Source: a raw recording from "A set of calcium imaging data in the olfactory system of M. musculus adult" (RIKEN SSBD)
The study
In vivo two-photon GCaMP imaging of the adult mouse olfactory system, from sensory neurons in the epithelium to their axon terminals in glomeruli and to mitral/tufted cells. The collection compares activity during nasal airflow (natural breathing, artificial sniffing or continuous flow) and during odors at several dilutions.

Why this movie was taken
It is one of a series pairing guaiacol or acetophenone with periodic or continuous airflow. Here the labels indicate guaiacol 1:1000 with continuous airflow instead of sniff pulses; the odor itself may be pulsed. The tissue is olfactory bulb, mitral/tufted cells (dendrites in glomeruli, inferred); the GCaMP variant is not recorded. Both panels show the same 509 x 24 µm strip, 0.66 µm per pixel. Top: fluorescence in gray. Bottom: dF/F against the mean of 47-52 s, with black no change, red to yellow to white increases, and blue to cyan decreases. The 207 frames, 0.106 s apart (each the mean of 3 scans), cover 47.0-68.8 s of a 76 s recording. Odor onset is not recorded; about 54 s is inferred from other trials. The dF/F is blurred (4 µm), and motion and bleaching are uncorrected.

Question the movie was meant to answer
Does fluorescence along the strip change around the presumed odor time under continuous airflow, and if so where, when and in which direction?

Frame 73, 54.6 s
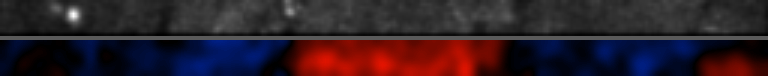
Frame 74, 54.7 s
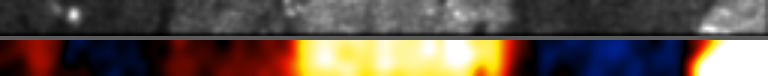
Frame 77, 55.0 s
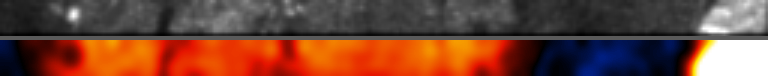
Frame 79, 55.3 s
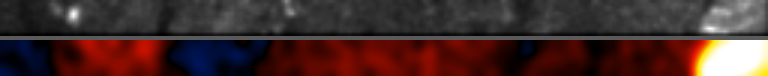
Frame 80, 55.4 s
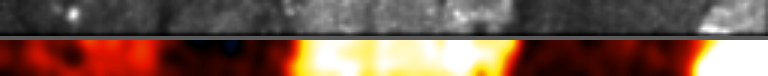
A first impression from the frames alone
A regular 0.61 s burst train in a trial labelled continuous airflow, starting and stopping abruptly. The frames show no beat for more than 7 s, then ten bursts in the in-between neuropil from 54.6 s to about 60.2 s, then silence. The interval matches the artificial-sniff interval of the series, and the notes report the same train in a repeat trial. The notes also say that in a periodic-airflow trial this neuropil pulses equally with and without guaiacol. It may therefore respond to changes in flow or pressure and be almost blind to steady flow, so the apparent odor response here could be largely mechanical (inference). Pulsed odor delivery, a mislabelled trial or a circuit rhythm remain possible.

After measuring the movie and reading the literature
Ten-beat train looks like pulsed odor delivery
In trials labelled steady airflow, parts of a mouse's smell center flash ten times at 0.60 s intervals, and the pattern across the tissue fits odor delivered in ten puffs somewhat better than hidden bursts of air, although no valve or flow record exists to settle it.

No record of valves, flow or odor comes with these movies, and no clean-air control exists for the continuous condition. What is seen is therefore stronger than what can be said of its cause.

Seen: the burst train is real. In the middle region (C) ten bursts run from 54.66 to 60.15 s, 0.601 s apart. Outside the train, C's beat is 0.6% or less of the beat the same fit finds under periodic air. All 4 continuous-flow trials have ten bursts at that period in the same window, in C and E for guaiacol and in D and E for acetophenone. Motion, focus, repeated frames, averaging and excerpting do not explain it.

The shared period, within 0.5% of the clean-air beats of the periodic trials, makes an outside pacer almost certain (inference). Whether air or odor is pulsed is less certain.

The best evidence is region D. It lags C by 58-60 degrees to clean air, 132 degrees when air and guaiacol pulses coincide, and 217-221 degrees in the two continuous guaiacol trials. All 13 air-responsive D columns agree, but they form one region. If the continuous trials held the same air pulses, D should resemble the coinciding case. B and E, weak to clean air, join strongly, and each odor has its own map.

Several measurements weaken this. D rises early in 19 of 19 clean-air pulses and 0 of 16 continuous-trial pulses, but in only 2 of 6 pulses when air and guaiacol coincide, so its missing rise cannot alone exclude air. Of 49 air-responsive columns, 33 do respond to the first continuous-trial pulse. F keeps an air-sized beat. Adding air and odor effects predicts D loosely and A badly. A different adaptation state could also shift D.

The first reader's premise, that C pulses equally with and without guaiacol, holds for amplitude (0.097 against 0.103) but C is not blind to the odor. Guaiacol makes C rise 29 ms early on the air clock, in 8 of 9 pulses, while A stays put, and C is suppressed for one to two seconds afterwards although air pulses continue.

So external pacing stands and 'largely mechanical' is not supported, with a valve-linked pressure contribution still open. I favour odor puffed ten times into near-constant flow, at about 75%.

That would be ordinary. The nearest paper opened shows mitral and tufted cells following pulsed odor under flow held about constant; another shows steady clean flow imposes no rhythm. The probable source paper could not be opened. Only D's timing is left as possibly new, in one region of one strip.

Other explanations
- Odor pulses plus a sizeable pressure transient at each valve switch (about 15%). For: A, C and F respond; D's early rise is also mostly cancelled in 48 with odor (2 of 6). Against: D's lag should then resemble 48's 132 deg, not 217-221; adaptation could rescue this rival.
- Largely mechanical response to flow pulses (about 6%). For: same cadence; 33 of 49 air-responsive columns respond. Against: B and E recruited, D near-antiphase, acetophenone-Con map unlike the air map (-0.37 to -0.47), C's timing shift and after-suppression under guaiacol.
- Circuit or respiratory rhythm released by steady odor (about 2%). Against: 0.601 s in four trials and two odors, sharp stop, match to the artificial-sniff clock.
- Mislabelled periodic trial (about 1%). Against: C beat at 0.6% or less of the air beat before and after in 45 and 46.
- Motion, focus or display artefact (under 1%). Against: stable registration and static spot, region-specific phases, no repeated frames.
Loss of C's train under acetophenone is not evidence either way: acetophenone silences C under real air pulses too (44).

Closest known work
Nearest opened: PMC9145232 (Dasgupta et al. 2022; passages read). Mouse mitral/tufted cells follow pulsed odor at 2-20 Hz while a counter-phased blank valve keeps flow about constant, explicitly to offset mechanosensory responses. Same: pulsed odor, near-constant flow, locked output. Differs: electrophysiology, natural breathing, other odors. Left as new after it: only the region-specific timing of D, unconfirmed.
- PMC3027679 (rat, 2011; passages read): continuous deodorized airflow imposes no slow bulb rhythm (27 trials, 3 rats), while respiration-modulated airflow does. Same: silence under steady flow, beat under periodic air. Differs: rat, LFP and units, no odor pulses in steady flow in the passages read.
- PMC8127944 (Lewis et al. 2021; passages read): mitral/tufted GCaMP6f glomeruli track fluctuating plumes. Differs: irregular plumes, widefield, no separation of air pulses.
- PMC7378796 (passages read): sniff-locking in GCaMP signals, citing Iwata 2017. Differs: no odor pulses in steady flow in the passages read.
- Iwata et al. 2017: not openable; probable source.

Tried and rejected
- D's missing early rise as proof against air pulses: withdrawn as stand-alone evidence, because it is also missing in 4 of 6 pulses of 48 with odor.
- First-pulse response of all air-responsive columns: 33 of 49 respond, so it does not separate odor from air.
- C amplitude: about equal with and without odor in 48, larger in Con (0.16 against 0.10); brightness differs between trials, so not diagnostic.
- C's phase advance from sine fits: depends on the frequency fitted (27 or 16 deg), replaced by half-rise timing (29 ms).
- C under acetophenone: not diagnostic, silenced in 44 too.
- Region A: vector sum over-predicts (0.08 against 0.048).
- Absolute train phase: not used, differs between trials.
- Trial 44 registration before versus after gave a spurious 250 px shift, a failed match after activity changed; motion in 44 is thus unmeasured late in that file.
- The D pulse counts come from an automatic onset rule that scored 7, 9 and 6 odor pulses of about ten in 45, 46 and 48.

